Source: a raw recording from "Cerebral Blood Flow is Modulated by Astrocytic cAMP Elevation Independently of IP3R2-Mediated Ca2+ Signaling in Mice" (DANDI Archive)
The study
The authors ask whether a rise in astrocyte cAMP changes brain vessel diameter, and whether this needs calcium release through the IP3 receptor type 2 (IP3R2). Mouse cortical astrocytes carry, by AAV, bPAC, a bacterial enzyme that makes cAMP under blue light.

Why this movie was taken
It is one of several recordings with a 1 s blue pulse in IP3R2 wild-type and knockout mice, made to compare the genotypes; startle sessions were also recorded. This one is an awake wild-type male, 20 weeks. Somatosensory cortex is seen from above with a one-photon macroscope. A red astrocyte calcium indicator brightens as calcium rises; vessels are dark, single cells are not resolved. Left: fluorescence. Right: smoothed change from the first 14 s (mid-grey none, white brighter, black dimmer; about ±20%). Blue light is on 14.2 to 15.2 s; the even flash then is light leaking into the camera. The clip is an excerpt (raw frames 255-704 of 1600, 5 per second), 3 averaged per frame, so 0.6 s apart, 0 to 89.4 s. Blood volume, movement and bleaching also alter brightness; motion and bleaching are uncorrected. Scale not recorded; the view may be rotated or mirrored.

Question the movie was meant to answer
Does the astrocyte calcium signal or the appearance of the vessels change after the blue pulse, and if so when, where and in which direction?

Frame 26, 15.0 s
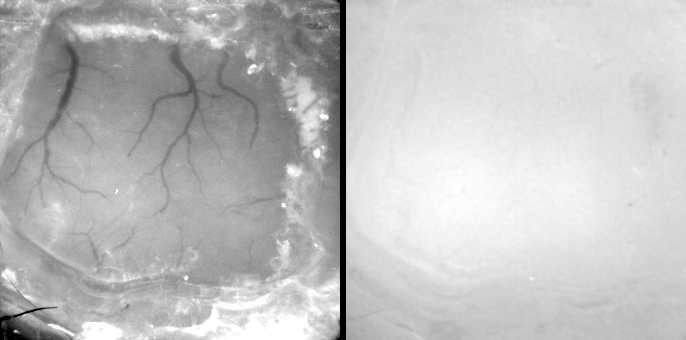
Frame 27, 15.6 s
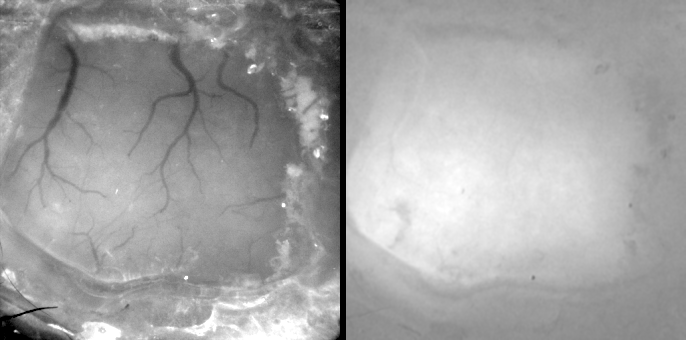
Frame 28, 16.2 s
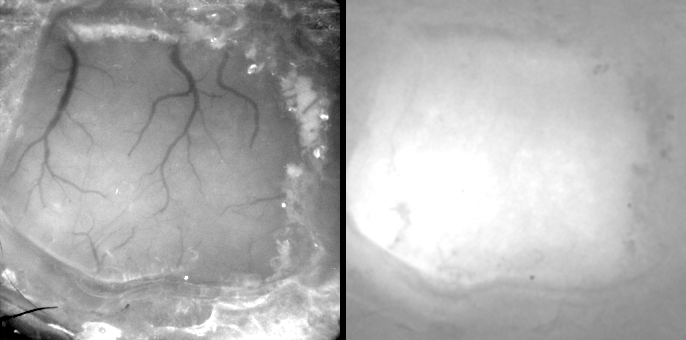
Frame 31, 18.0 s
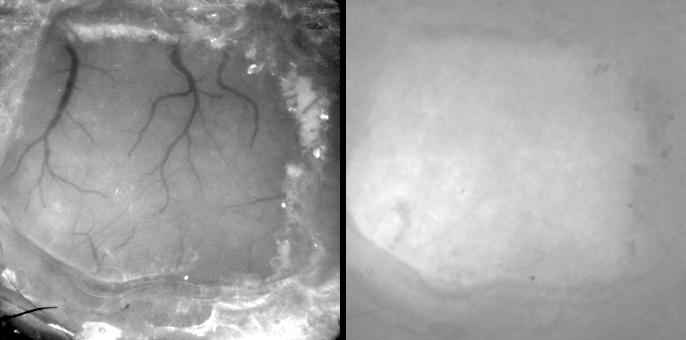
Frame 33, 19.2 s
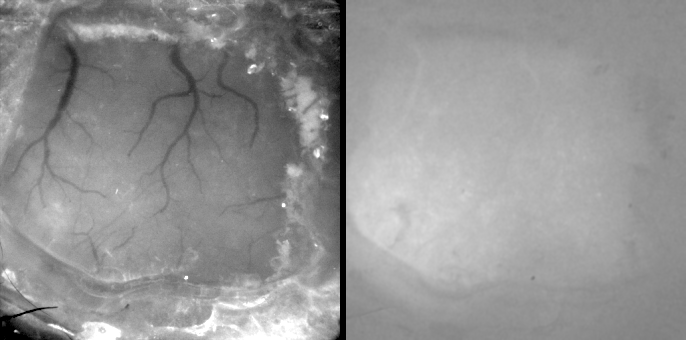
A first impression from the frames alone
Astrocyte signal keeps growing in the dark after the blue pulse, then falls while cAMP should still be high. Seen: with the light off, the cortex is 15 to 18% up at 15.6 s, peaks near 22% at 16.8 s, and has lost about half by about 19.5 s, changing in place without a front. Direct photoactivation or leak should decay from light-off, so growth in the dark favours a cellular response. Established: in other work bPAC activity outlasts a short pulse by seconds. Inference: the fast fall suggests that release adapts (IP3R2 inactivation, store depletion, PKA feedback) instead of following cAMP. A light-evoked noradrenaline surge with the same timing is not excluded.

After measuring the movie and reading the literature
Astrocyte signal keeps rising after blue light ends
In 4 of 5 recordings with a one-second blue flash, the astrocyte signal over the mouse cortex kept brightening in the dark for about a second or more; in the main one it then lost half its height within about 4 seconds of light-off but kept about a third until some 20 seconds after, and no movie here can say what triggers the rise or why it falls.

No movie here lacks bPAC, and none reports cAMP, haemoglobin or noradrenaline. What triggers the rise and why it falls are therefore untested.

The observation itself is sound. In the lower-left cortex, brightness is 18.1% above baseline in the first dark frame, 22.3% at 16.8 s and 10% by 19.8 s. All 99 of 99 cortical blocks grow in the dark and peak within half a second of each other. The growth, 3.7 points, is larger than any other two-frame rise tested in the movie, though later bumps reach 2.95. Four-fifths of the peak is already present when the light is off. The image is still, and the compared frames all follow light-off, so averaging did not make it.

The fall is partial. About 30% of the peak lasts as a bumpy shoulder from 22 to 35 s.

Growth in the dark exceeds each movie's own fluctuations in 4 of 5 pulse recordings; the exception is 77, the same mouse again. Subtracting the view edge leaves 3 of 5. The knockout matters most: its peak, 7.5%, is under half of the 17-18% in 3 of 4 wild-type recordings, yet its growth in the dark matches the main movie. One partly clipped knockout cannot settle this, but the growth is not shown to depend on IP3R2.

Is the signal cellular? In 77 a comparable flash leaves about 3%, against about 17%. A fixed optical effect, such as leak or photoswitching, would not differ so much; up to 3-4.4% of optical signal remains possible. This argument rests on one pair of recordings, and 77 drifted, moved 0.55 pixel and is dimmer.

The trigger may be bPAC: its cAMP-gated current peaks 1.2 s after a flash and halves in 10 s in neurons. It may be arousal by the flash: air puffs raise astrocyte calcium without detectable cAMP change, and arousal waves are IP3-dependent. The startle movie of this mouse decides nothing. I put bPAC as main trigger at about 60%.

Adaptation of release is possible but unsupported. Ordinary decay of a calcium transient suffices, and calcium ending before cAMP is known for noradrenergic drive. The nearest opened paper, PMC10487464, shows calcium outlasting a 1 s blue pulse with a Gq receptor; only the bPAC time course would be new, and the source paper, which could not be found, probably plots it. The drop between two recordings of one mouse is a lead needing recording order and behaviour.

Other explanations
(1) Flash-evoked arousal and noradrenaline, alone or added: about 35%. For: rapid widespread rise; air puffs raise astrocyte calcium without detectable cAMP change; arousal waves are IP3-dependent (abstract); habituation would explain 77. Against: startle movie 78 of the same mouse has no clear surge, weak evidence because startle times are unknown and sampling is 2 s. (2) Photoswitching: occurs in mApple-based sensors, not in jRCaMP1; the indicator is not named in the record. Against for the bulk: 77, and growth in the dark. Not excluded: a part up to 3-4.4%, enough to be all of 77 and up to about half of the knockout signal. (3) Leak: ends with the pulse; view edge in 77 returns to 0 +/- 13 raw units. Rejected for dark frames. (4) Blood volume or photodilation: light dilates naive vessels without astrocyte calcium rise (anaesthetised mice), and added blood should darken tissue; under 10% for the main rise. It may shape the knockout undershoot, and a darkening could hide signal in 77 (fit offset -3.4). (5) Movement: at most 0.11 px in the main movie, but 0.55 px in 77, so the small signal in 77 is unsafe.

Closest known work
Nearest opened: PMC10487464 (overlapping authors): 1 s blue light on astrocyte Opto-alpha1AR raises endfoot calcium; the discussion gives about 30 s. Same kind of pulse and a calcium rise outlasting it; differs in using a Gq receptor and not cAMP. What is left as new here is only the time course with bPAC, probably already in the source. PMC6981284 (opened): noradrenergic fibre stimulation, calcium ends (66 s) while cAMP stays up (118 s); air puffs raise calcium only. Same dissociation; no bPAC. PMC8522238 (opened): bPAC current outlasts a flash; neurons, no calcium. PMC12554215 (opened): DdPAC in cortical astrocytes, potentiation without IP3R2, blood-flow increases; no matching calcium trace in the passages read. PMC10110578 (opened): brief IP3-dependent astrocyte calcium wave on arousal. PMC5290324 (opened): blue light alone does not raise astrocyte calcium. PMC4846379 (opened): photoswitching of red indicators. PMC4298566 (opened): bPAC in sperm, little help.

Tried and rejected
Right-panel values at the peak (clipped). Leak, movement and a travelling front for the main movie. Blood volume was judged only by vessel contrast. Using 77 as a leak template gave 3.6, 6.4, 12.4, 14.9, 15.2% over 14.4-16.8 s, suggesting onset within the pulse, but it assumes equal light in both. Two-exponential fits had undetermined slow parts, so no slow time constant is claimed. The startle movie, meant as a positive control for arousal, showed no event clear of the bone trace and decides nothing. Withdrawn from my first version: that dark growth repeats in 4 of 4 other pulse movies and is weak in the knockout, and that optical effects are bounded at 3%; a check shows 3 of 4, equal growth in the knockout, and a bound of up to 4.4%.

